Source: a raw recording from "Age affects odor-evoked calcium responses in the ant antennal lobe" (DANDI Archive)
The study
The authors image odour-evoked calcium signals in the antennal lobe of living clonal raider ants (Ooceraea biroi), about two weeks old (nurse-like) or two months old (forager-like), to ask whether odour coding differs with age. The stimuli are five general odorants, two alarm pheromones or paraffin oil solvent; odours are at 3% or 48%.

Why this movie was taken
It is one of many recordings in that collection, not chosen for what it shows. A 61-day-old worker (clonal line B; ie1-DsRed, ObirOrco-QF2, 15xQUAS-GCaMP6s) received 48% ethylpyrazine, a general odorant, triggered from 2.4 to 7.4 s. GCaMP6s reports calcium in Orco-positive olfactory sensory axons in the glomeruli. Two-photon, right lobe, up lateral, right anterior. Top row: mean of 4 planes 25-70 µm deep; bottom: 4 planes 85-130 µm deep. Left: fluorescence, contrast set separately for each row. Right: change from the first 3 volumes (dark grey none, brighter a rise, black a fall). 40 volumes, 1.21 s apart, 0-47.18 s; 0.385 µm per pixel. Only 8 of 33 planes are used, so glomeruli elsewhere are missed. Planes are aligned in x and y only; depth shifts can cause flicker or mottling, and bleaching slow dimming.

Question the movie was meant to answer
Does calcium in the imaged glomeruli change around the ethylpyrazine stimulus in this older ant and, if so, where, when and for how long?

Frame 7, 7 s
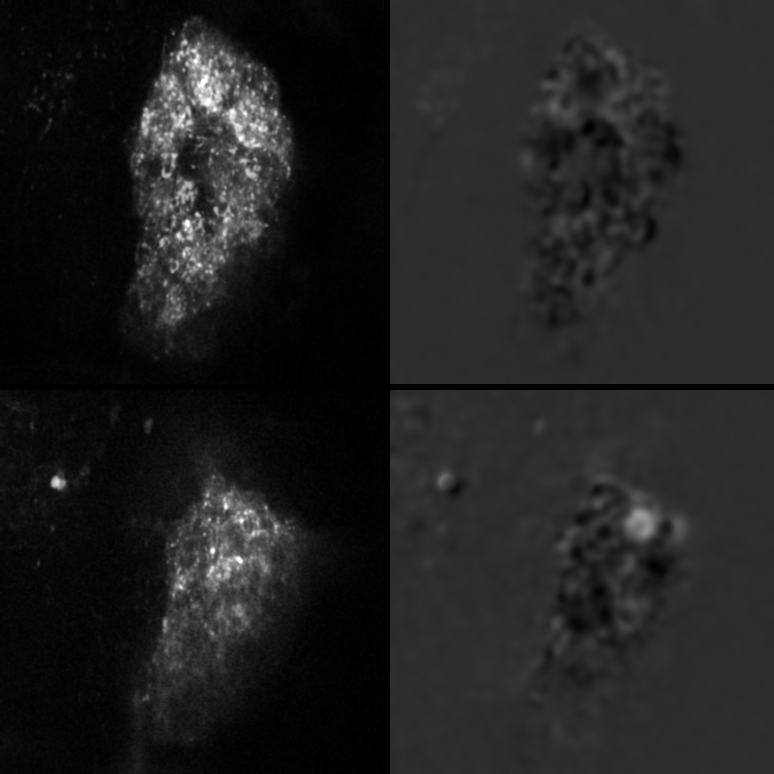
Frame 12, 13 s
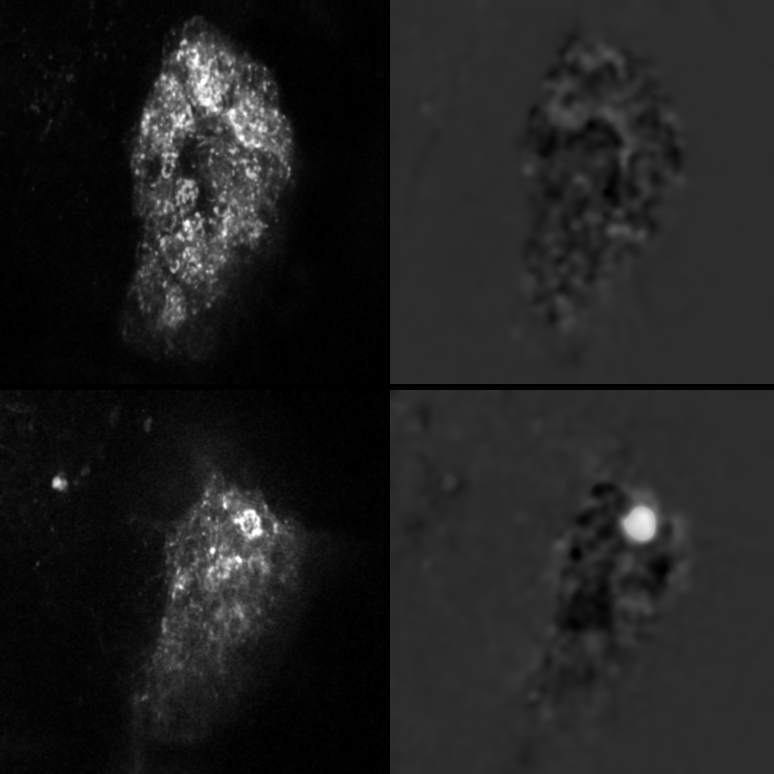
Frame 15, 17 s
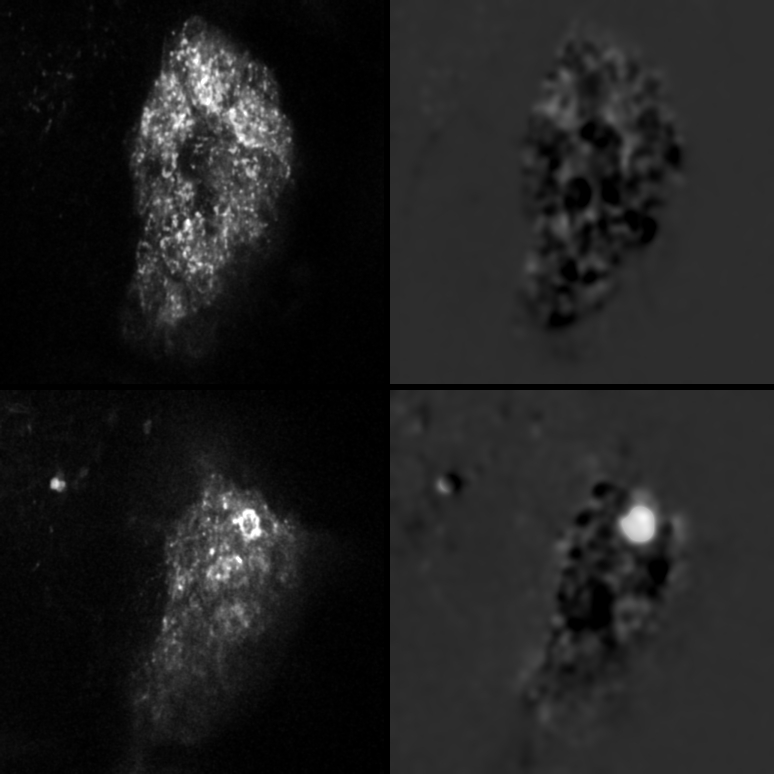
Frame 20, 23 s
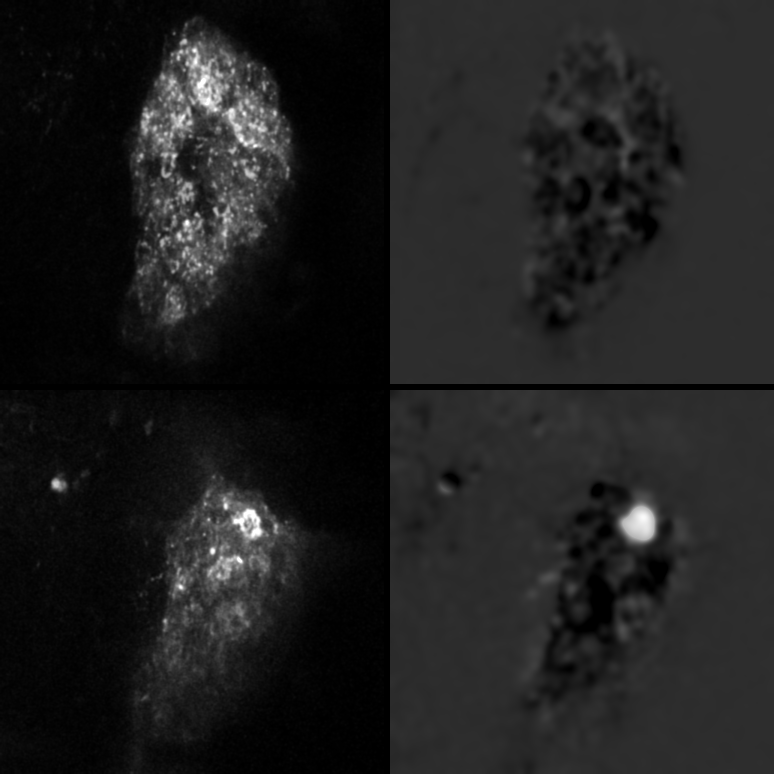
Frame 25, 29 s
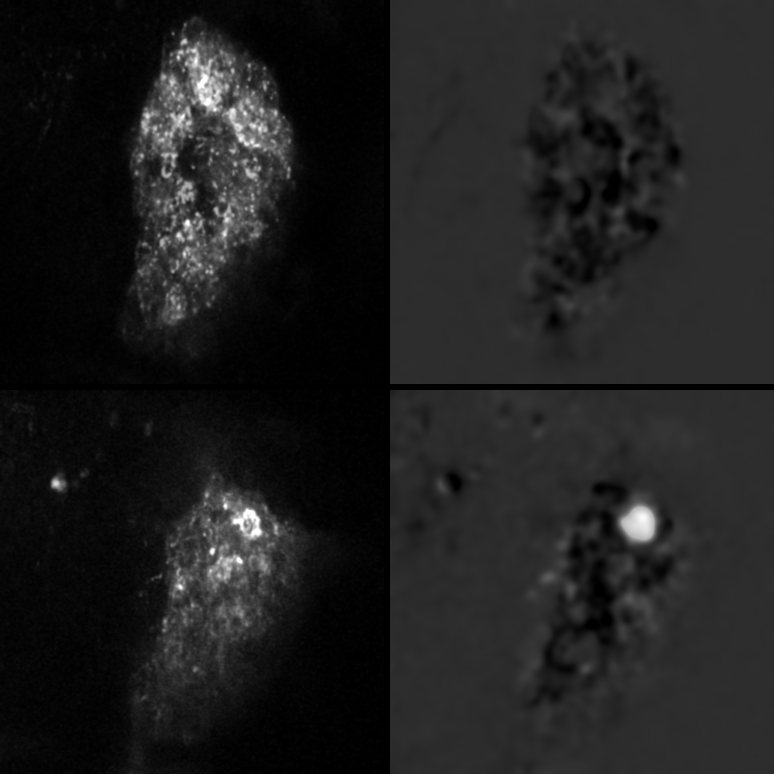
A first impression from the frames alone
Sensory axon calcium stays high for about 40 s after a 5 s odour trigger. Seen: the compact patch rises by 7 s, plateaus near 16 s and is still about 123% above baseline at 47 s, with no return to rest. Unresponsive deep neuropil dims by a similar fraction, so even the slow easing may not be recovery. Known: GCaMP6-type sensors release calcium within about a second, so the sensor alone cannot hold this level. Inference: the axons are still driven, by lingering ethylpyrazine, slowly deactivating or sensitised receptors, or a terminal that clears calcium slowly. Near absence of adaptation at a high dose is the unusual part.

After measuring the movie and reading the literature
Ant smell glomerulus stays active after odour stops
In 4 of 4 recordings from three older clonal raider ants, one patch of smell-sensing nerve endings was still brighter than at rest about 40 seconds after a 5-second ethylpyrazine trigger, but whether lingering odour or the cells themselves cause this was not tested.

The cause was not tested: no vapour measurement, solvent, flush, 3% or young-ant movie exists here. What is seen is persistence. In 4 of 4 ethylpyrazine trials from three ants aged 60-61 days, a compact deep patch on the lateral-anterior side of the lobe was still above rest at 47 s, about 40 s after the 5 s trigger ended. With patches chosen only from their early response, it stood above every comparison site in each lobe, narrowly in rec_16037497. A near-flat plateau is less general: 2 of 4 trials, including this one; the others fell to 0.52 and 0.62 of peak.

In the main movie the patch rises from about 6 s, plateaus by 16-18 s near dF/F 1.9 and ends at 1.62, while surrounding tissue loses 20%.

Could processing make it? The movie averages four planes 15 µm apart and aligns only in x and y. Display clipping flattens the plateau, yet never-clipped pixels end at 1.28. The background pattern drifts (correlation with baseline down to 0.79), but that drift is unrelated to the patch's level (r -0.02), and a ring-shaped glomerulus appears in place. Elsewhere it matters more: pattern and patch fall together in rec_16048387 (r 0.75), and rec_16037497 jumps at 18-22 s. Averaging planes could merge neighbours and cannot prove the same glomerulus in each ant.

Indicator kinetics alone are too fast. With 3-hexanone (one trial) the matching place decays with tau 27 s, so duration seems to depend on odour. I favour ethylpyrazine still acting on receptors, as lingering vapour or slow shut-off, about 60%. Late recruitment of other glomeruli fits this. Against a single lingering stimulus, in two of the other ethylpyrazine trials another structure responds before the patch and then falls; slow shut-off or clearance in this axon class stays a serious rival.

4-methyl-3-heptanone evoked no rise in the patch (0 of 1). There it began bright and faded, which could be activity left from an earlier trial, but trial order is unknown, focus could explain it, bright pixels fade nearly as much, and the ant's other two trials did not start that bright.

The nearest paper opened is the source, PMC11265976: it counts ethylpyrazine responders, and its one kinetic remark is slower 3-hexanone decline in PGb of old ants. Its figures and data files were not viewable. Sustained receptor-axon calcium is known in flies (PMC6581506). What remains new is a case of a known kind: one odour, 48%, three old ants.

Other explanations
(a) Glomerulus-specific slow shut-off or slow calcium clearance as a main or added cause, about 33%. For: earlier responders fall while the patch stays; the same place has the slowest tau to 3-hexanone. Against: a more sensitive receptor would look the same, and the patch's earlier onset to 3-hexanone (5 s against 6-7 s) suggests higher sensitivity. But for ethylpyrazine the patch starts later than those falling structures, which counts against high sensitivity as the sole answer. (b) Pure odour-independent slow clearance, about 4%: opposed by the faster 3-hexanone decay, in one trial of one animal. (c) GCaMP6s kinetics or saturation alone, under 3%: it decays in seconds (established), and signal falls elsewhere in the same trial. (d) Depth shift, drift, bleaching or clipping, under 3% for the main movie: see the report. Depth motion may shape rec_16037497's jump at 18-22 s and rec_16048387's decline.

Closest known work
Nearest: PMC11265976 (opened), same data; slower decline of 3-hexanone responses in PGb of old ants; different odour and glomerulus, ethylpyrazine kinetics not described. PMC6581506 (passages opened): fly receptor-axon calcium stays sustained during a 2 min odour while firing adapts, and a caption notes activity outlasting the stimulus in DL1 and DM6; odour measured there by photoionisation detector. PMC2841603 (passages opened): Camponotus projection neurons, return over seconds, sometimes prolonged tonic after 1 s odours; second-order cells and far shorter. PMC9028461 (review, passages opened): odour-specific deactivation defects in flies lacking binding proteins. PMC6038709 (passages opened): sodium-calcium exchanger shapes calcium decay in fly receptor neurons. PMC13733831 (abstract only): same line, pupal spontaneous activity. Left as new: only that an ethylpyrazine response in one recurring deep patch outlasts the trigger by at least 40 s, in three old ants at 48%.

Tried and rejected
Reading the 4-methyl-3-heptanone patch as dim and flat was wrong: the search had moved off the glomerulus; after registration it is bright and fading. Late-brightness ROI choice was circular and replaced by early-chosen ROIs. The first null test returned undefined values in three movies and was rerun. A persistence rank was uninformative in rec_16043272, where nearly everything persists. The patch in rec_16048387 is displaced about 14 px and matched with moderate confidence (late pattern r 0.81, but its early pattern resembled resting main only at 0.67). Identity of the glomerulus across ants rests on position alone.

